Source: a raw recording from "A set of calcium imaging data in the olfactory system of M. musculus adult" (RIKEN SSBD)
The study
In vivo two-photon GCaMP imaging (Olympus FV1000) of the adult mouse olfactory system, from sensory neurons and their axon terminals to mitral/tufted cells. The collection was made to compare activity during nasal airflow (natural breathing, artificial sniffing or continuous flow) and during odors at several dilutions.

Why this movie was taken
It is one odor trial of many, not chosen for what it shows. The mouse is tracheotomized; GCaMP3 (brighter when calcium rises) is in mitral/tufted cells, inferred to be dendrites in glomeruli. Limonene 1:100 (from the file name); artificial sniffing, one cycle per 0.6 s (inferred). Stimulus times are not recorded; odor onset near 55 s is inferred from other trials in the series, offset unknown. Both panels show the same 509 x 509 µm field. Left: fluorescence, lightly smoothed. Right: blurred dF/F against the 48-53 s mean: black no change, red +30%, yellow +80%, white +150% or more, blue -25%, cyan -50%. 88 frames, 0.429 s apart, 39.9-77.3 s of an 81 s recording, 3-frame running mean. No motion or bleaching correction; sniffs are not resolved, and fast flicker or banding may be aliasing.

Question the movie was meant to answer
Does mitral/tufted fluorescence change around the presumed odor period, and if so where, when and in which direction?

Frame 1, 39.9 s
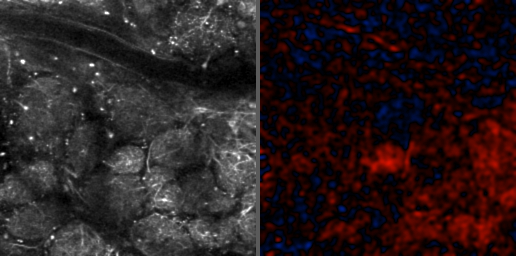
The mitral and tufted cells filmed here are the output neurons of the olfactory bulb. Each usually sends one apical dendrite into a single glomerulus, where its tuft receives glutamate from sensory axons that share one odorant receptor, while periglomerular and other interneurons inhibit both the axon terminals and the tufts. The rounded patches of GCaMP3-filled neuropil, crossed by brighter dendrite-like processes, are probably these glomeruli; the dark, branchless band above them is a blood vessel, where no neurons express the sensor. Limonene should excite the glomeruli whose receptors bind it, and may suppress others through inhibition. Because the mouse breathes through a tracheal tube, the pump alone sets nasal airflow, which in other work can itself drive sensory neurons mechanically.

About 15 s before the presumed odor, the tufts are not at one uniform resting level. Calcium is modestly higher than in the later reference period in a small, compact glomerulus near the centre, in the process beside it and in the large glomerulus at the right, whereas a glomerulus just above the central one is slightly lower. These differences follow glomerular borders, so they probably reflect spontaneous or airflow-driven activity, although uncorrected bleaching could add to the widespread weak elevation.

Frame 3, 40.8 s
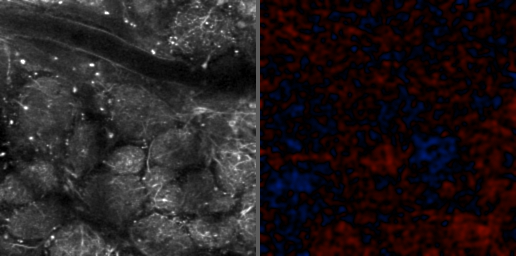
Calcium in the mitral/tufted tufts drops within about a second, well before the presumed odor. The small central glomerulus, the process beside it and the large right-hand glomerulus lose most of their excess, and the lower-right glomeruli stay only slightly raised. The glomerulus immediately right of the central one falls below its reference level, as does a small one near the left edge, while the glomerulus above the centre, low earlier, drifts back up toward reference.

Bleaching is too slow and too uniform to explain this, so I would now give it less weight for the earlier elevation. More likely, spontaneous or airflow-driven input has waned and calcium is being cleared from the dendrites. Local inhibition might help push some tufts lower, but reduced excitation would look the same. The changes are small and brief, and sniff-locked activity aliased by the slow sampling could also produce them, so they mainly show how much the baseline wanders.

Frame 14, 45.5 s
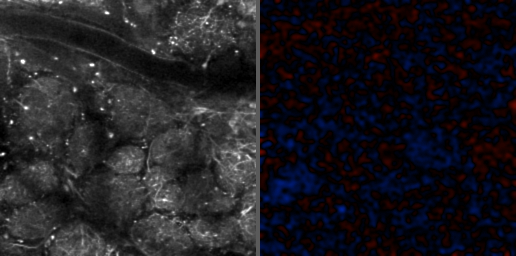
The mitral/tufted tufts are still in a wandering baseline about 10 s before the presumed odor, but the wandering has two tempos. The large right-hand glomerulus and the lower-right group stay modestly raised, strongest around 43.3 s, then sink close to reference by 45.5 s, when only a faint excess remains at the right. Slowly waning spontaneous or airflow-driven input is a plausible cause, and the glomerular borders argue against bleaching alone.

The small central glomerulus instead rebounds at 41.6 s, fades and partly returns, so the loss at 40.8 s was a flicker and not the lasting waning of input I suggested. Its right-hand neighbour and the small left-hand glomerulus are low together at 40.8, 42.5 and 45.5 s and nearer reference at 41.6 s. A 0.6 s sniff sampled every 0.429 s would alias to about 1.5 s, so these dips may be sniff-locked activity and need not be inhibition.

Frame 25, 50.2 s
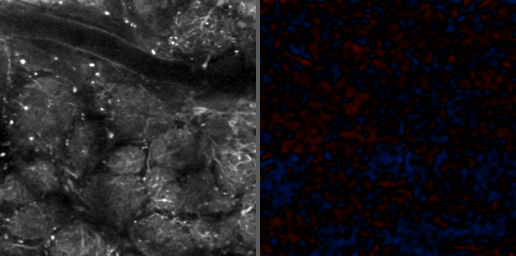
The mitral/tufted tufts keep fluctuating glomerulus by glomerulus, with no sustained response before the presumed odor. Calcium in the small central glomerulus does not build steadily but flickers, with small peaks at 46.3 and 47.6 s (about 6 and 9% above reference), is almost back by 48.5 s and falls slightly below reference by 50.2 s. The bottom glomeruli rise briefly at 46.3 s, the large right-hand one is weakly raised until about 49.4 s, and the dim glomerulus of the lower-right group dips weakly at 46.8-48.1 s. Because neighbours move in opposite directions, a single field-wide brightness change cannot explain this; each tuft probably follows its own receptor-specific airflow or spontaneous input, shaped by local inhibition.

The small left-hand glomerulus dips again at 47.2 and 50.2 s. Those times roughly fit the aliased sniff rhythm I suggested, but the missing clear dip at 48.5 s leaves it unproven there. The central glomerulus makes a better case, since its peaks, with those at 41.6, 42.9 and 44.6 s, are about 1.5 s apart. The calm after 48 s does not show that input has stopped, since these frames help define the reference.

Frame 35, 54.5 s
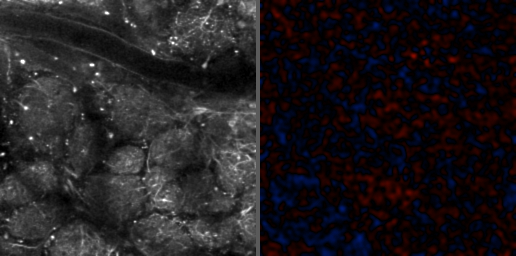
The mitral/tufted tufts are still fluctuating without a sustained response just before the presumed odor. Calcium stays close to reference until 52.4 s, apart from a weak dip in the central and right tufts at 51.5 s and a brief rise in the small left-hand glomerulus at 52.4 s. At 53.2 s neighbours diverge: the lower-right glomerulus with bright dendrites rises while the one directly below it dips with a sharp border, as does the central glomerulus's right-hand neighbour.

By 53.7 s those dips have gone and many tufts on the right are modestly raised together, but most of this excess is lost by 54.5 s. A shared burst of airflow-driven or spontaneous input is likelier than odor, because the rise does not last, although the inferred onset is uncertain. Sniff-locked tufts with different phases could produce the opposite signs without lateral inhibition. The left-hand glomerulus, low again at 53.2 and 54.5 s, only partly fits the aliased rhythm.

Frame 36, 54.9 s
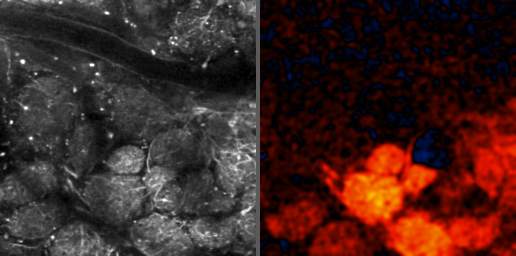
The mitral and tufted cells now begin a strong, glomerulus-specific response that fits the presumed limonene onset. Within one frame, tuft calcium rises most in the large glomerulus just below the small central one, to about 50% above reference. The central glomerulus, its small neighbour with bright dendrites and the bottom glomerulus follow closely, near 40%, and the right-hand and lower-left ones rise less. Dendrite-like processes beside the strongest glomeruli brighten too. Sensory axons carrying limonene-sensitive receptors are probably releasing glutamate, which depolarizes the tufts and opens calcium-permeable channels. The frame averaging blurs exact onset and probably understates the jump.

The response is selective: glomeruli above the central one stay near reference, and the dim part of the lower-right group rises only about 5-10%. The central glomerulus's right-hand neighbour dips slightly, mainly on its left side, with sharp borders against its active neighbours. Interglomerular inhibition could cause this, but that glomerulus also dipped as much before odor, so one frame cannot settle it.

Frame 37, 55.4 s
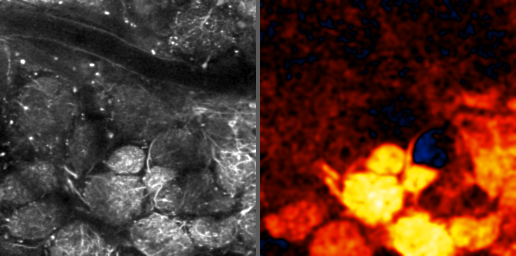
The odor-driven tufts show more calcium, and the ranking set in the first frame holds. The large glomerulus below the central one reaches about 100% above reference; the bottom one, the small one with bright dendrites and the central one follow, the right-hand glomerulus is near 55%, and the lower-left ones stay weakest. Most of these tufts have doubled together, which is what a three-frame average makes of one abrupt jump, so a gradual build-up over successive sniffs need not be involved. Sensory glutamate release and the tuft calcium it drives probably rose within about one frame interval.

The central glomerulus's right-hand neighbour stays just below reference, mainly on its left side, while a process curving along its border brightens; that process probably serves a different glomerulus. Its average dip has hardly deepened while its neighbours doubled, so any inhibition is either slower than the excitation or still partly masked by the averaging. Loss of airflow-driven input remains equally possible. The dim lower-right glomeruli rise by less than 20%, so strong excitation remains selective.

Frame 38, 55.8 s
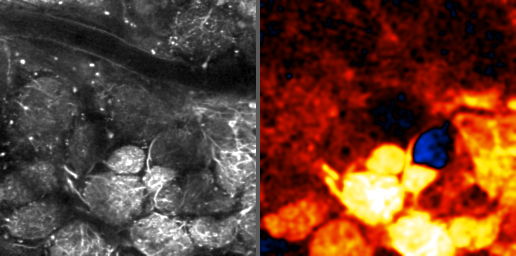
The odor-driven tufts complete an abrupt rise, and only the weaker glomeruli show a rise of their own tempo. The large glomerulus below the central one averages about 130% above reference, with parts at or beyond 150%, and the bottom one is close behind. The right-hand glomerulus has climbed in proportion with them, so it is weaker but not slower. Three similar increments in three averaged frames point to one jump in glutamate release and tuft calcium, not to calcium accumulating sniff by sniff. The lower-left glomerulus and the left-hand neuropil rise out of proportion now, so their recruitment is probably later. The paired processes at the large glomerulus's left edge brighten with it, so they are probably apical dendrites of its own mitral or tufted cells.

The central glomerulus's right-hand neighbour now falls clearly, to about 11% below reference on average and near 20% in its deepest parts. Its drop exceeds its pre-odor dips and comes roughly half a second after its neighbours' jump. That order suits odor-evoked inhibition arriving through interneurons, but lost tonic input cleared slowly from the tuft would look similar. The glomerulus above the centre stays at reference, so a uniform brightness shift is unlikely.

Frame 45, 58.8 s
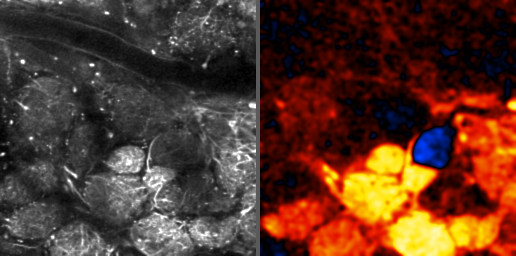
The odor-driven tufts pass their peak and settle into a lower, still strong response, each glomerulus on its own time course. The large glomerulus below the central one is maximal around 55.8-56.2 s, near 130% above reference, then slides to about 83%, so the bottom glomerulus, near 104%, now leads. The central, bottom and bright-dendrite glomeruli lose only about a fifth of their rise, whereas the right-hand one loses about 40%. The lower-left ones hold until about 57 s before weakening, and the faint recruitment in the left-hand neuropil and lower-right group partly fades. The central glomerulus also ripples by some 10% at about 1.5 s, the spacing expected from aliased sniffs, so the odor is probably reaching it sniff by sniff.

Sensory adaptation, or growing inhibition of axon terminals and tufts, could explain the decline; its unevenness argues against bleaching or simple odor removal, though a falling odor concentration could contribute.

The central glomerulus's right-hand neighbour deepens to about 15% below reference by 57 s and then holds steady. That steadiness does not fit its brief pre-odor dips and favours sustained odor-evoked inhibition, although lost tonic input remains possible. The glomerulus above the centre stays slightly low.

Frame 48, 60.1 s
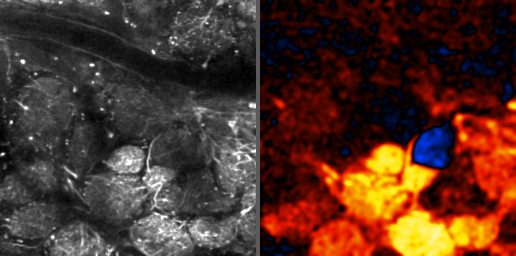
The odor-driven tufts keep losing calcium slowly and unevenly, with no new recruitment. The large glomerulus below the central one slips further, to about 70% above reference, and the right-hand and lower-left glomeruli also weaken. The processes between the vessel and the right-hand glomerulus lose a little more of their rise. The bottom glomerulus holds near 98% and the central one, apart from its ripple, near 88%, so sensory input to them probably continues. If odor had ended abruptly, all tufts would probably have fallen faster and together. Receptor adaptation or growing presynaptic inhibition, differing between glomeruli, fits better, though a gradual fall in odor concentration could drop the less sensitive ones first.

The central glomerulus's right-hand neighbour remains suppressed by about 15%, without measurable easing, although several of the active glomeruli are weakening. Its suppression therefore does not simply scale with their calcium; inhibition may already be saturated, may come mainly from the tufts that hold steady, or the tuft may have lost its tonic input.

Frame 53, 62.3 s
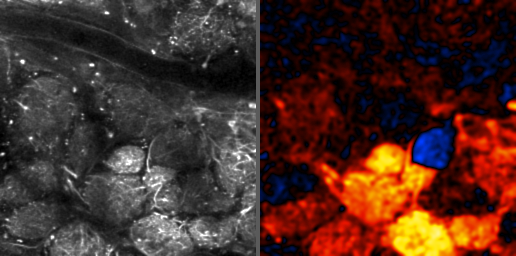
The odor-driven tufts continue their slow, uneven loss of calcium. The large glomerulus below the central one falls to about 50% above reference, the lower-left glomeruli and the bottom glomerulus's right-hand neighbour weaken, and the bottom glomerulus still leads near 80%. The central glomerulus ripples between about 75 and 85% with the aliased sniff spacing, so sniff-driven input to it continues. Adaptation or growing presynaptic inhibition remains plausible, and nothing yet marks a clear odor offset.

In the left-hand glomerular neuropil just above the lower-left glomeruli, the weak odor-period excess drains away and calcium ends about 2% below reference. This includes the small glomerulus that dipped before odor, and the change is no larger than those dips. It may be an emerging late inhibition or simply the baseline flicker, now less covered by weak excitation. The adjacent large left-hand glomerulus stays faintly raised, against uniform bleaching.

The central glomerulus's right-hand neighbour remains suppressed by about 15% and does not ease, which gives no evidence that inhibition is tracking its weakening neighbours.

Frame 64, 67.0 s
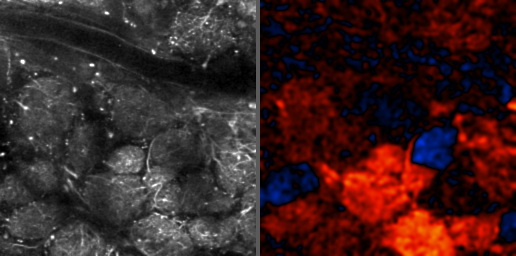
The odor-driven tufts hold a slowly sagging plateau until about 66 s, then lose calcium together, probably because limonene has ended. Through 66.1 s the bottom glomerulus stays near 75-95% above reference and the central one near 70-85%, still rippling with the sniff alias. By 67.0 s both have lost about half of their rise, as their neighbours and the right-hand glomerulus fall too. This shared fall suggests that sensory glutamate release has dropped and calcium is being cleared; it also supports adaptation or inhibition, not odor offset, for the earlier uneven decline.

The central glomerulus's right-hand neighbour stays about 15% below reference through the plateau and begins to ease at 67.0 s, in the same frame as the collapse. While suppressed, its sniff-linked ripple is only about a third of its pre-odor size, although the central glomerulus ripples strongly. Its airflow-driven input is therefore probably blocked, lost or shunted, whether in the sensory axons or by inhibition at the tuft.

The left-hand dip nearly vanishes at 64.0 s, as the lower-left glomerulus strengthens, and returns, deepest at 67.0 s at about 5%, perhaps after-inhibition or another baseline swing. The glomerulus beyond the vessel instead rises slowly, to about 9% above reference by the end; delayed recruitment is possible, since it ignores the plateau's decline.

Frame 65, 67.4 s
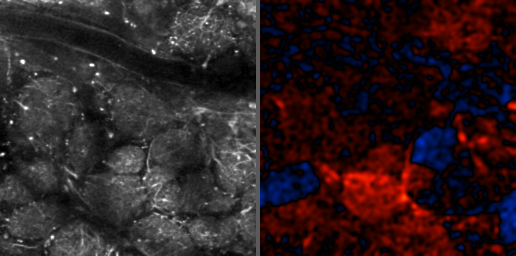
The mitral/tufted tufts continue their rapid shared loss of calcium, which strengthens the case that limonene-driven glutamate release has ended. The bottom glomerulus, which led the plateau, falls to roughly 10% above reference and the central one to about the same. The large glomerulus below them, near 18%, is now the strongest, so the ranking has reversed. It may still receive some input, from lingering odor or high receptor sensitivity, or it may clear calcium more slowly.

The process curving along the suppressed glomerulus's border and those beside the right-hand glomerulus now outlast much of the surrounding neuropil. Thick dendrites have less membrane per volume, so they probably extrude calcium more slowly than fine tuft branches.

The central glomerulus's right-hand neighbour has eased to about 8% below reference, roughly half of its suppression, so its release runs alongside the collapse of excitation, a little more slowly. Parts of the lower-right group also slip below reference, most clearly at the edge, perhaps through after-inhibition or a baseline swing.

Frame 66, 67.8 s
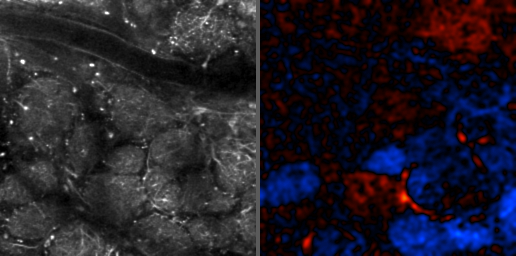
The odor-driven tufts do not settle at rest but overshoot it, and the pattern of excitation and suppression partly swaps. The bottom glomeruli and the central one, still raised a frame ago, fall roughly 15% below reference, and the small glomerulus with bright dendrites dips by about 9%. Their baseline therefore probably included tonic airflow-driven or spontaneous activity that is now cut. Adapted sensory neurons, lingering GABAergic inhibition of their terminals, or afterhyperpolarization of the mitral/tufted cells could do this. Strong excitation alone does not predict the undershoot, because the large glomerulus below the central one stays slightly raised, as do the process curving from it and those beside the right-hand glomerulus.

The central glomerulus's right-hand neighbour recovers most of the way to reference, now only about 5% below. Its release started with the collapse and is finishing within about half a second of it. That fits inhibition driven by the active glomeruli, with calcium refilling slightly more slowly than theirs drains, though returning tonic input remains possible. The left-hand dip deepens to about 10%, and the glomerulus beyond the vessel stays modestly raised, which argues against a uniform dimming.

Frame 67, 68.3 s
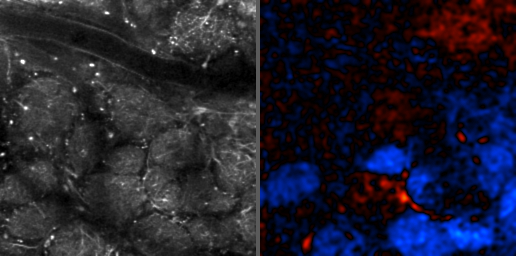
The post-odor undershoot deepens and spreads, so the tufts' resting drive is still suppressed. The bottom and central glomeruli sink further, to roughly 20% below reference on average, with the bottom glomerulus's right-hand neighbour deepest in places, at 30% or more. The right-hand glomerulus and the left edge of the small glomerulus with bright dendrites drop more clearly too. Adapted sensory neurons or lingering inhibition remain plausible, and averaging plus slow GCaMP3 would make even an abrupt loss of input look gradual.

The large glomerulus below the central one loses a little calcium but stays raised, strongest where the curving process meets it. Beside the right-hand glomerulus, the processes shrink to a few faintly raised segments while the tuft falls below rest; if they belong to its cells, slow clearance from thick dendrites explains this better than continuing input.

The central glomerulus's right-hand neighbour stays close to reference as the formerly excited glomeruli undershoot, so its release from suppression appears genuine.

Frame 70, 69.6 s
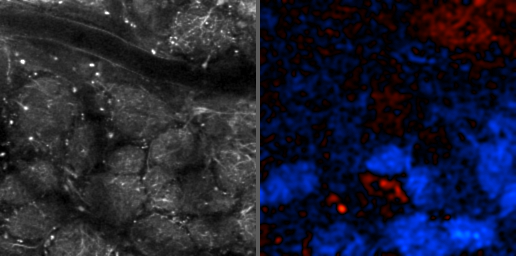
The post-odor undershoot has become a sustained state, so drive to the formerly excited tufts has not yet recovered. The central and bottom glomeruli stay roughly 20% below reference, and the right-hand glomerulus and the small one with bright dendrites sink further and more uniformly. More than a second of steady depression outlasts what averaging alone would create and fits adapted sensory neurons or lingering presynaptic inhibition, though a long afterhyperpolarization remains possible. In other work on mitral/tufted GCaMP, habituation after a much longer odor pulse was traced to the sensory neurons and not to their synapses (PMC4585128).

The process curving from the large glomerulus fades almost to reference, which supports delayed calcium clearance rather than continuing input. The large glomerulus keeps a shrinking excess along its upper-right side. A spot on the processes at its left edge brightens, but slight motion could mimic that.

The central glomerulus's right-hand neighbour rises weakly above reference at 68.7-69.1 s, then returns close to it. Rebound from inhibition is possible, but the rise is no larger than baseline flicker, and averaging could spread one bright sample over these frames.

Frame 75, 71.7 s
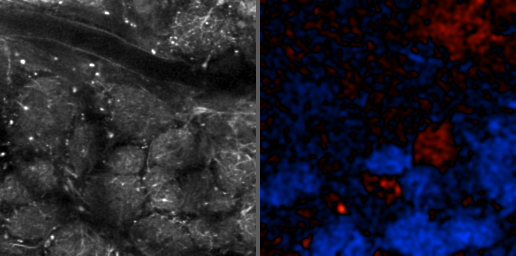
The formerly excited tufts begin a slow, uneven recovery, so their resting drive is probably returning. The undershoot eases in the central glomerulus, the small one with bright dendrites, the left-hand area and the bottom glomerulus's right-hand neighbour, yet most remain roughly 10-15% below reference. The glomerulus left of the bottom one dips slightly further. Recovery over seconds fits sensory neurons regaining sensitivity or presynaptic inhibition wearing off.

The central glomerulus's right-hand neighbour, suppressed during odor, rises across its whole tuft at 70.4 s, weakens, then reaches about 9% above reference at 71.7 s. With the rise at 68.7 s, these peaks are close to the 1.5 s spacing of aliased sniffs, and the ripple is back to its pre-odor size. So the peaks most likely report restored sniff-driven input; only the mean, a few percent above reference, leaves room for rebound or relief from inhibition by its quiet neighbours.

The large glomerulus's upper-right patch and the spot at its left edge shrink little. Slow calcium clearance now explains them less well; local continuing activity or slight tissue displacement could.

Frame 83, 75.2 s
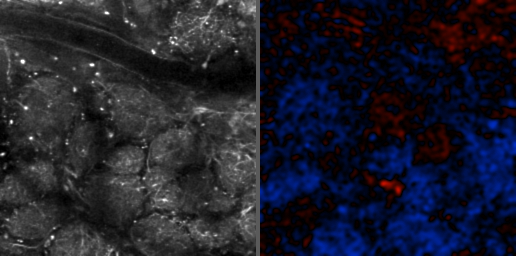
The formerly excited tufts keep recovering gradually, so their resting drive is probably still returning. The central and bottom glomeruli climb from roughly 15% to about 8-9% below reference, while the right-hand glomerulus barely eases. Such slow return still fits sensory neurons regaining sensitivity or presynaptic inhibition fading.

The central glomerulus's right-hand neighbour waxes and wanes but stays weakly above reference, with peaks near 73.4 and 74.7 s that continue the 1.5 s spacing expected from aliased sniffs. The peaks are therefore probably sniff-locked input, and only the raised mean might reflect relief from inhibition. The glomerulus above the centre also becomes weakly and unsteadily raised.

The spot at the large glomerulus's left edge vanishes by 73.0 s, while the upper-right patch persists. Faint paired streaks along the vessel wall suggest slight tissue displacement, so neither feature securely reports calcium.

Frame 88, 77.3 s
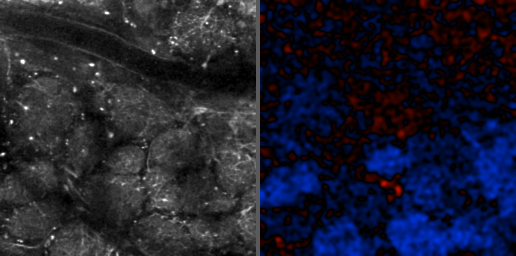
The formerly excited tufts have not returned to their resting state by the end of the movie, about 10 s after the presumed odor offset. The central, right-hand and bottom glomeruli ease toward reference until about 76.4 s, but by 77.3 s all are again roughly 13-14% below it, and the left-hand area drops with them. The steady recovery I described at 75.2 s was therefore too simple: sniff-linked swings probably ride on a lasting reduction of drive. Adapted sensory neurons or lingering presynaptic inhibition could both cause that reduction. The glomerulus above the centre stays weakly raised, so uniform bleaching cannot explain it.

The central glomerulus's right-hand neighbour fades at 75.6 s, returns at 76.4-76.9 s and falls to about 4% below reference at 77.3 s. The left-hand area is lowest at the same two times, which supports shared airflow timing and weakens any claim of sustained rebound.

The large glomerulus's upper-right patch persists as the vessel-wall streaks fade, so slight displacement explains it less well, but its cause remains open.

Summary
Mitral and tufted cells relay odor signals from the olfactory bulb. Each glomerulus pools sensory axons that share a receptor, and local interneurons adjust both the axon terminals and the mitral/tufted tufts. From 39.9 to 54.5 s, tuft calcium wandered modestly, glomerulus by glomerulus, partly at the 1.5 s spacing expected from aliased sniffs. At 54.9 s a group of glomeruli brightened abruptly, probably because limonene-sensitive axons released glutamate. Allowing for frame averaging, most of them rose within about one frame; the lower-left ones were slower. The large glomerulus below the central one led, averaging about 130% above reference at 55.8-56.2 s. Calcium then declined unevenly, consistent with adaptation or growing inhibition, and the bottom glomerulus took the lead. Meanwhile the central glomerulus's right-hand neighbour fell, about half a second later than the excitation, to about 15% below reference. The excited tufts lost calcium together from 67.0 s, presumably after odor offset. Most then undershot by about 20%, while the suppressed neighbour, easing from the same moment, reached reference by about 68.5 s. Recovery was partial and fluctuating, and at 77.3 s many tufts were still about 13% low.

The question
The movie answers this largely. Fluorescence clearly changes near the presumed onset: strong increases begin at 54.9 s in the central, bottom, right-hand and lower-left glomeruli, and one glomerulus decreases with sharp borders (clear from 55.8 to 67.4 s). Glomeruli above the centre change little. The increases collapse by 67.8 s, and most become decreases, shown at 68.3 and 77.3 s. Two other trials of the same field with the same label repeat the pattern of excitation, suppression and undershoot, with onsets within about half a second, so place, direction and approximate timing are reliable. Attribution to limonene is not settled: stimulus times are unrecorded and there is no blank trial. Individual sniffs are unresolved, and small changes lie within baseline wandering. Calcium decreases also cannot separate inhibition from lost excitation.

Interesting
1. One glomerulus was suppressed throughout its neighbours' response, began recovering as they collapsed and finished within about a second. While suppressed, its sniff-linked ripple shrank to about a third, as if its sniff-driven input were blocked or lost. This could be interglomerular inhibition; excited and suppressed glomeruli side by side are known from other mitral/tufted imaging (PMC11908152). I am confident of the suppression, which recurs in the repeats, but only moderately of the cause. Imaging its sensory terminals and local GABA-receptor block would test it; terminals that keep their activity would favour inhibition of the tuft itself.

2. Excited tufts undershot for about 10 s, suggesting that their baseline includes tonic drive, later reduced by sensory adaptation or presynaptic inhibition. Nasal airflow does support resting glomerular activity in other work (PMC13116878). I am confident of the undershoot, though bleaching could deepen it slightly; the mechanism is open. Stopping airflow should lower the baseline if it is airflow-driven, and terminal imaging with GABA-B block could separate the causes.

3. The leading glomerulus changed during the response, and the early leader showed little or no undershoot. Glomeruli may differ in adaptation or calcium clearance. The ranking change is clear, but the cause is speculative; its late bright patch recurs in the repeat trials and is unexplained. Concentration series, glutamate imaging and motion-corrected recordings would test this.

